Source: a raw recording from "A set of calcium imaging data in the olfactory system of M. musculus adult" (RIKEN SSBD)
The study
In vivo two-photon GCaMP imaging of sensory neurons in the nasal epithelium, their axon terminals in olfactory bulb glomeruli, and mitral/tufted cell dendrites and cell bodies. The experiments compare activity during nasal airflow (natural breathing, artificial sniffing or continuous flow) and during odors at several dilutions.

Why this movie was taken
It is one of a series of short scans of the dorsal bulb in a living, anesthetized mouse, showing mitral/tufted cell dendrites in glomeruli with GCaMP3 (brighter when calcium rises). No odor is listed. The airflow condition and sniff times are unknown, and several files share this caption, so its place in the series is unsure. Both panels show the same 509 x 56 µm strip (0.66 µm per pixel, enlarged 3x). Top: fluorescence in gray, fixed contrast, lightly smoothed. Bottom: dF/F against the whole-movie mean, 5 µm blur: black no change, red +12%, yellow +32%, white +60% or more, blue -10%, cyan -20%. 120 frames, 0.061 s apart, 0.0 to 7.3 s. No motion or bleaching correction; detector offset not subtracted. The baseline includes any activity, so blue means below the movie average. The recording was not chosen for its content and may be uneventful.

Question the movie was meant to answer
Without a listed odor, does dendritic calcium fluorescence change over time, and if so, where in the strip and with what timing?

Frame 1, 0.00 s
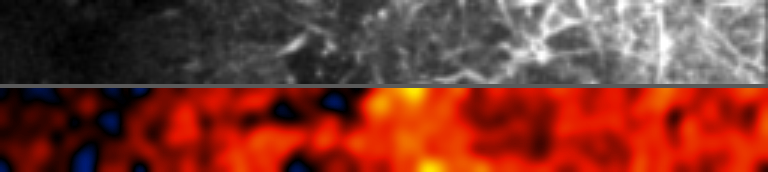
Mitral and tufted cells, the output neurons of the olfactory bulb, send apical dendrites into glomeruli, where axons of sensory neurons sharing one odorant receptor release glutamate onto them. Depolarization opens calcium channels and NMDA receptors, and the calcium that enters brightens GCaMP3. Periglomerular and short-axon cells shape this drive. In other work, many olfactory sensory neurons also respond to the mechanical force of airflow, so breathing alone can rhythmically drive glomeruli; the scan can test whether dendritic calcium fluctuates without a listed odor.

The dendrites branch and cross densely at the bright end of the strip, thin out through the middle and are barely resolved at the dim end, probably because expression or depth differs; resting brightness therefore does not rank activity. Calcium fluorescence already sits above the movie mean across most of the labelled neuropil, by roughly 10%, and reaches about 20–30% in a patch some 65 µm wide near mid-strip, a size that fits one glomerulus. The neighbouring dendrites toward the bright end are closer to their mean, so the elevation is uneven. The scan may have begun during or just after a response, but bleaching could also raise the first frame everywhere. Mixed small values at the dim end are probably noise.

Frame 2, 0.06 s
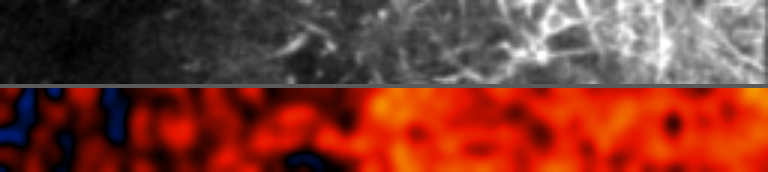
Dendritic calcium is still climbing in much of the bright half of the strip while the mid-strip patch begins to give up its excess. Dendrites from the patch to the bright end gain about two points, to roughly 11-14% above their mean, while the patch averages about 15% against 17% before and loses most of its 20-30% spots. Bleaching alone would lower fluorescence, so it cannot explain the gain. Calcium may still be entering these dendrites, through shared sensory drive or coupling among mitral/tufted cells, but a single 61 ms step could also reflect noise or slight brain movement.

In cortical neurons GCaMP3 takes about 0.2 s to lose half its signal after a spike train [PMC3465963], so the quick loss of the brightest spots was probably noise, while the small fall in the patch average is within reach of the indicator. The patch remains somewhat above its neighbours, with a fairly sharp edge on the dim side, so one more active glomerulus is still a fair reading. Beyond that edge values stay lower and shift in place, as expected of weak signal.

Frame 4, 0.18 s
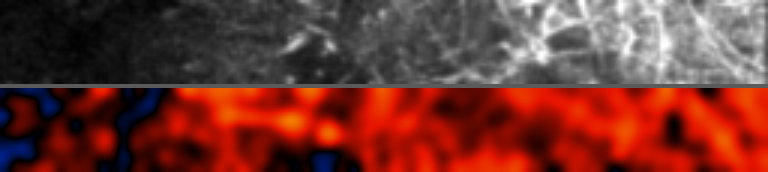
Calcium fluorescence is easing in the dendrites of the bright half, from roughly 12–15% above their mean to about 8–12%, with weak gaps opening just beyond the mid-strip patch. A slow, shared fall like this fits calcium being pumped out and GCaMP3 releasing it after earlier activity, though bleaching could add to it.

The sparser neuropil on the dim side of the patch does the opposite: over two successive frames a zone roughly 100 µm wide climbs to about 10–18%. Bleaching cannot produce a rise, so a neighbouring glomerulus may be receiving its drive slightly later, as happens in other work when glomeruli respond at different phases of a breath. Its strongest spots, however, lie along a short bright process beside a small dip, so slight brain movement may contribute, and the signal there is weak. The sharp edge I described at 0.06 s was therefore not a stable boundary of activity.

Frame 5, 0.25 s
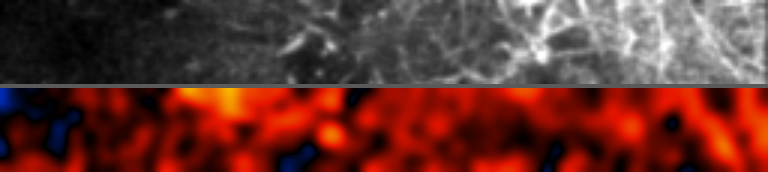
Dendritic calcium fluorescence keeps easing in the densely labelled half, now mostly about 5–10% above the mean, with patches reaching baseline. Two intervals of decline in the same direction fit calcium clearance and slow unbinding from GCaMP3 better than flicker does, though bleaching could still contribute. The fall is uneven: a strip along an oblique dendrite near the bright end stays at about 15–18%. That dendrite may be clearing calcium later, or a small sideways shift of a bright process may be producing the strip.

The sparser neuropil on the dim side has not joined this decline. Its strongest signal, roughly 25–30%, now lies in diffuse neuropil about 40 µm wide, away from the short bright process, while one of the two spots near that process has faded. This makes movement of the process a less complete explanation and slightly favours a separately timed glomerular input, but few photons come from here, so a single-frame peak may be noise.

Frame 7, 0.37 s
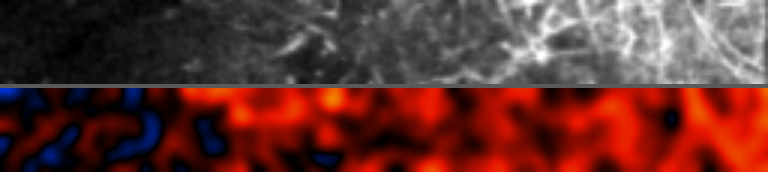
Mitral/tufted dendrites have finished one fall in calcium fluorescence and started another rise. From 0.06 to 0.31 s the densely labelled dendrites sank in small steps from about 12% above the mean to about 4%; by 0.37 s they are back near 8%, and the bright end climbs from about 7% to 11%. Bleaching cannot reverse, and a rise shared across some 200 µm is not pixel noise. A fall over about a quarter of a second followed by a quicker recovery has the shape expected when calcium is cleared and then re-enters, perhaps with renewed sensory drive, although a change of focus on one breath could also do this.

The mid-strip patch barely joins, gaining about a point after losing most of its early excess. The sparser neuropil beyond it eases from its 25-30% peak but stays patchily raised over roughly 100 µm, mostly near 10% with brighter spots. That persistence makes a single-frame noise peak an incomplete explanation and is compatible with a decaying glomerular response. The oblique dendrite also stays high, but a small lasting displacement could do the same. The dimmest end stays near its mean.

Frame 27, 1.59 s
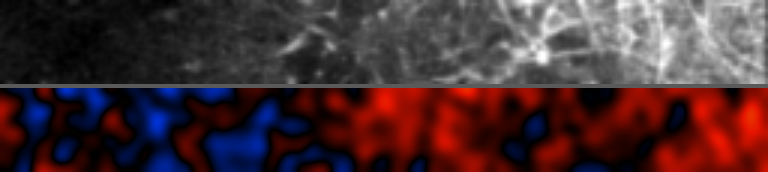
Mitral/tufted dendrites have lost most of their early calcium elevation, but in pulses: about every 0.37 s the densely labelled dendrites brighten and fade. They peaked near 10% above the mean at 0.43 s and 5% at 0.86 s, managed only a weak rise near 1.2 s, and have risen again to about 3%. The bright end pulses with them, at about 13, 13 and now 7-8%. Several repeats at that spacing fit input once per breath, since anesthetized rodents breathe at 2-4 Hz and airflow without odor drives sensory neurons [PMC7378796]; breathing-linked movement remains the rival. The slower decline beneath fits calcium clearance after a stronger episode, with some possible bleaching.

The mid-strip patch behaves partly on its own. It fell to about 2% below its mean at 0.67 s, rebounded to about 11% at 0.86 s and stayed weakly raised between pulses, now averaging about 6%, as if its glomerulus received a longer drive. The sparse neuropil sank to about 4% below its mean by 1.2-1.3 s and remains low.

At the bright end the oblique dendrite faded between about 0.6 and 1.3 s while a straight process beside it sharpened, and this has partly reversed. One process replacing another points to a slow change of focus there.

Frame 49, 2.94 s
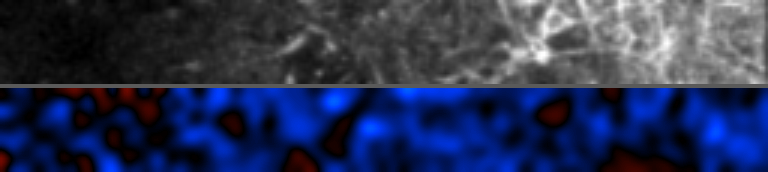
Mitral/tufted dendrites have lost the slow part of their calcium elevation, leaving a small, fast rhythm around a lower level. The dense dendrites crested again near 1.96, 2.33 and weakly 2.64 s, at most about 2% above their mean, and sank between crests. The deepest trough came at 2.88 s, about 5-6% below the mean and 7% at the bright end, and the dense dendrites have already begun to climb from it. The present low is therefore mainly one phase of a cycle about 0.37 s long, probably the gap between breath-linked inputs, rather than a settled quiet state. Inhibition from periglomerular cells could deepen such troughs, though nothing here isolates it.

The mid-strip patch lost its separate elevation by about 1.96 s and is now at its own low, about 5% below its mean. Loss of the rise within half a second fits drive ending and calcium being cleared.

The sparse neuropil did something different: from 1.66 to 1.84 s it rose weakly, averaging about 2-3% with spots above 10%, while the dense dendrites were falling. A later or separate glomerular input could do this, but the rise is small for such dim tissue. "Below the mean" need not mean suppression, because the baseline includes active periods.

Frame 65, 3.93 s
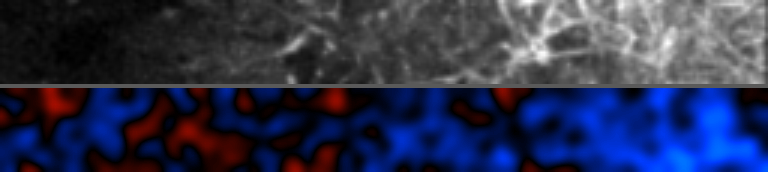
Mitral/tufted dendrites have been through three more calcium cycles since 2.94 s and are in a trough again. The dense dendrites crested weakly at 3.07 s, at about 3% above the mean near 3.4 s and most strongly at 3.74 s, averaging about 5% with spots near 9%. Between these they sank about 7% below the mean at 3.25 s, more briefly at 3.56 s, and now about 4%, with 8% at the bright end. Recovery after each trough rules out bleaching as the main cause of the lows.

The latest fall is spread over three steps, about 0.18 s, close to the half-decay of GCaMP3 measured in cortical neurons [PMC3465963], so calcium clearance can account for much of it. Crests about 0.37 s apart suit breathing under anesthesia and probably airflow-linked glomerular drive, though no respiration was recorded and small breathing movements are not excluded.

The mid-strip patch did not keep strict time. It was raised from 3.50 to 3.68 s, averaging up to about 4%, and peaked at 3.56 s while the dense dendrites were between crests. Its glomerulus may receive drive at another phase or hold it longer. The sparse neuropil showed no clear rhythm and has drifted back to its mean.

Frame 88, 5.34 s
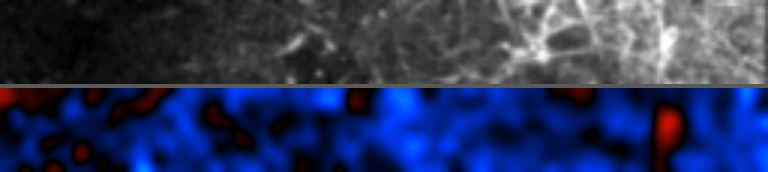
Mitral/tufted dendrites of the sparse neuropil have had a calcium rise of their own, now over. From 4.17 s it began along one side of that region, spread over roughly 90 µm by 4.23-4.29 s with spots of 15-24%, and faded over about 0.3 s. The dense dendrites and mid-strip patch were below their means meanwhile. A local, diffuse rise that grows for several frames and then fades at a rate GCaMP3 can follow fits a separate glomerular input better than noise or whole-field movement.

The dense dendrites kept cycling, with small crests near 4.11, 4.48, 4.85 and 5.21 s. The last reached about 2% on average, with patches nearer 6-8%, and they are now back to about 4% below the mean. Part of that last fall came in one step, so noise or movement may have sharpened it. The patch stayed mostly low.

One compact structure among the dense dendrites, a thick process or cell body roughly 10-15 µm across, has stayed about 8-15% above its mean since about 4.4 s, through crests and troughs. It may have its own calcium load, perhaps from a burst of spikes in one cell. It had been climbing slowly from below its mean since about 2.7 s, however, so a gradual focus change is at least as likely.

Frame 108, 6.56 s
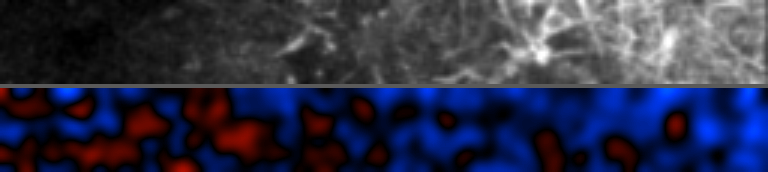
Mitral/tufted dendrites in the sparse neuropil have been through a second, larger calcium rise of their own. This neuropil was about 4% below its mean at 5.34 s. It began to brighten on one side at 5.95-6.01 s, averaged about 11% above the mean at its 6.13 s peak, with spots near 27%, and spanned roughly 140 µm with a sharp edge just past the short bright process. It then declined step by step to about 1% by 6.38 s, and only weak patches remain. That fading, with a time constant near 0.2 s, is compatible with calcium clearance and GCaMP3 unbinding.

The rise shares ground with the one at 4.17-4.48 s but started from the opposite side and reached farther, so one or more neighbouring glomeruli were probably driven again. The sharp edge, the process staying in place and the low level of the dense dendrites argue against whole-field movement. Airflow could supply the drive, but its timing is unknown.

The dense dendrites continued their small cycle, cresting near 5.58, 5.95 and 6.38 s and sinking about 3-5% below the mean between; they were in a trough when the sparse neuropil peaked. The compact structure lost its elevation by about 5.77 s and is now only slightly raised, so its calcium load or focus change was temporary.

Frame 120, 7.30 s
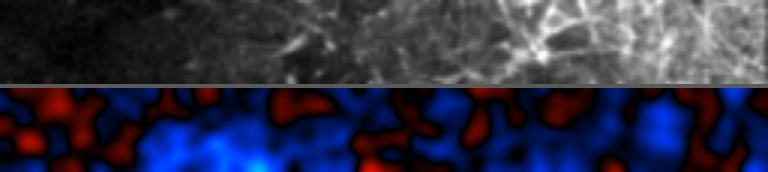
Mitral/tufted dendrites in the dense half have gone through two more fluorescence cycles and returned to values near their mean. They averaged about 3% above the mean at 6.69 s, sank to about 5% below at 6.93 s, and rose again to about 2% at 7.05-7.12 s with patches near 6%. The mid-strip patch joined both rises. The cycle has kept its spacing of about 0.37 s, as repeated glomerular input with each breath could produce. Bright processes and the neuropil between them gain in the same proportion over the cycle, which is unlike simple sharpening, though axial movement cannot be excluded without a calcium-insensitive marker.

Slower focus change does appear locally. The straight process near the bright end that sharpened at 0.6-1.3 s has sharpened again since about 6.8 s, and the compact structure returned to about 14% at 6.75 s before losing most of it by 6.93 s. Its brightenings are therefore weak evidence for a burst in one cell.

The sparse neuropil did not share the rhythm. It has drifted to about 4% below its mean, with deeper spots, much as it was before its 6 s rise. This low does not undercut the rises at 4.17-4.48 and 5.95-6.38 s, which were larger and built up over successive frames. Fluorescence thus varies by region without a listed odor, but this scan cannot assign it to breathing.

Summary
Mitral and tufted cells receive glutamate from sensory axons in glomeruli; depolarization admits calcium into their dendrites and brightens GCaMP3, which takes about 0.2 s to lose half its signal after a spike train in cortical neurons [PMC3465963]. Dendritic fluorescence began high, averaging about 17% above the movie mean in the mid-strip patch, 10-11% in the dense dendrites and 8% in the sparse neuropil, and declined over one to two seconds. On top of this the dense dendrites, out to the bright end, pulsed through the whole scan: 20 crests about 0.37 s apart (2.7 Hz), usually 5-8% from trough to crest. The mid-strip patch shared the rhythm weakly and also had slower rises, near 0.86, 1.53 and 3.56 s. The sparse neuropil showed no clear rhythm but rose by itself at 4.17-4.48 s and more strongly at 5.95-6.38 s, after a weak rise at 1.66-1.84 s. One compact structure stayed bright from about 4.4 to 5.5 s and briefly near 6.75 s. Sensory drive shaped by local inhibition could produce the rhythm and the local rises. Bleaching may have enlarged the early decline, and slow focus changes affected some processes near the bright end.

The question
Mostly answered. Without a listed odor, dendritic fluorescence changes in three ways. An early elevation, largest in the patch, decays over one to two seconds. A steady 2.7 Hz rhythm occupies the strip from the patch to the bright end, with no clear delay along it, and is absent or undetectable in the sparse neuropil. Separate rises of 0.3-0.4 s cover about 90-140 µm of the sparse neuropil (peaks at 4.23-4.29 and 6.13 s) while the dense dendrites stay low. In-plane shifts are far below a micrometre. How much of the rhythm is calcium rather than axial movement, and whether airflow drives it, cannot be decided without respiration or a reference marker.

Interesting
1. The dense dendrites cycle at 2.7 Hz, within the 2-4 Hz breathing range of anesthetized rodents, in which tufted cells often lock to breathing without odor [PMC7378796]. Bright and dim parts gain in equal proportion, unlike simple defocus, and two other scans of the series show a 2.7-2.9 Hz rhythm, in one of them confined to a zone about 125 µm wide. I am confident in the rhythm, moderately in a neural origin. Recording respiration with a calcium-insensitive red marker, then bypassing nasal airflow, would test it.

2. The sparse neuropil lacks the rhythm but has two clear rises of its own, both peaking when the dense dendrites are near a trough, as does the weak one near 1.8 s. Neighbouring glomeruli may receive occasional drive at another phase of the breath. The rises are clear; the phase relation rests on three events. Repeated breath-aligned trials, with glomeruli mapped by odor, would test it.

3. A compact structure, a thick process or cell body, holds 8-15% elevation for about a second while its neighbours cycle. One cell may have fired a burst, but its slow drift from below the mean, and the fading and return of processes beside it, make a focus change at least as likely. Fast volumetric imaging or targeted electrical recording could distinguish them.

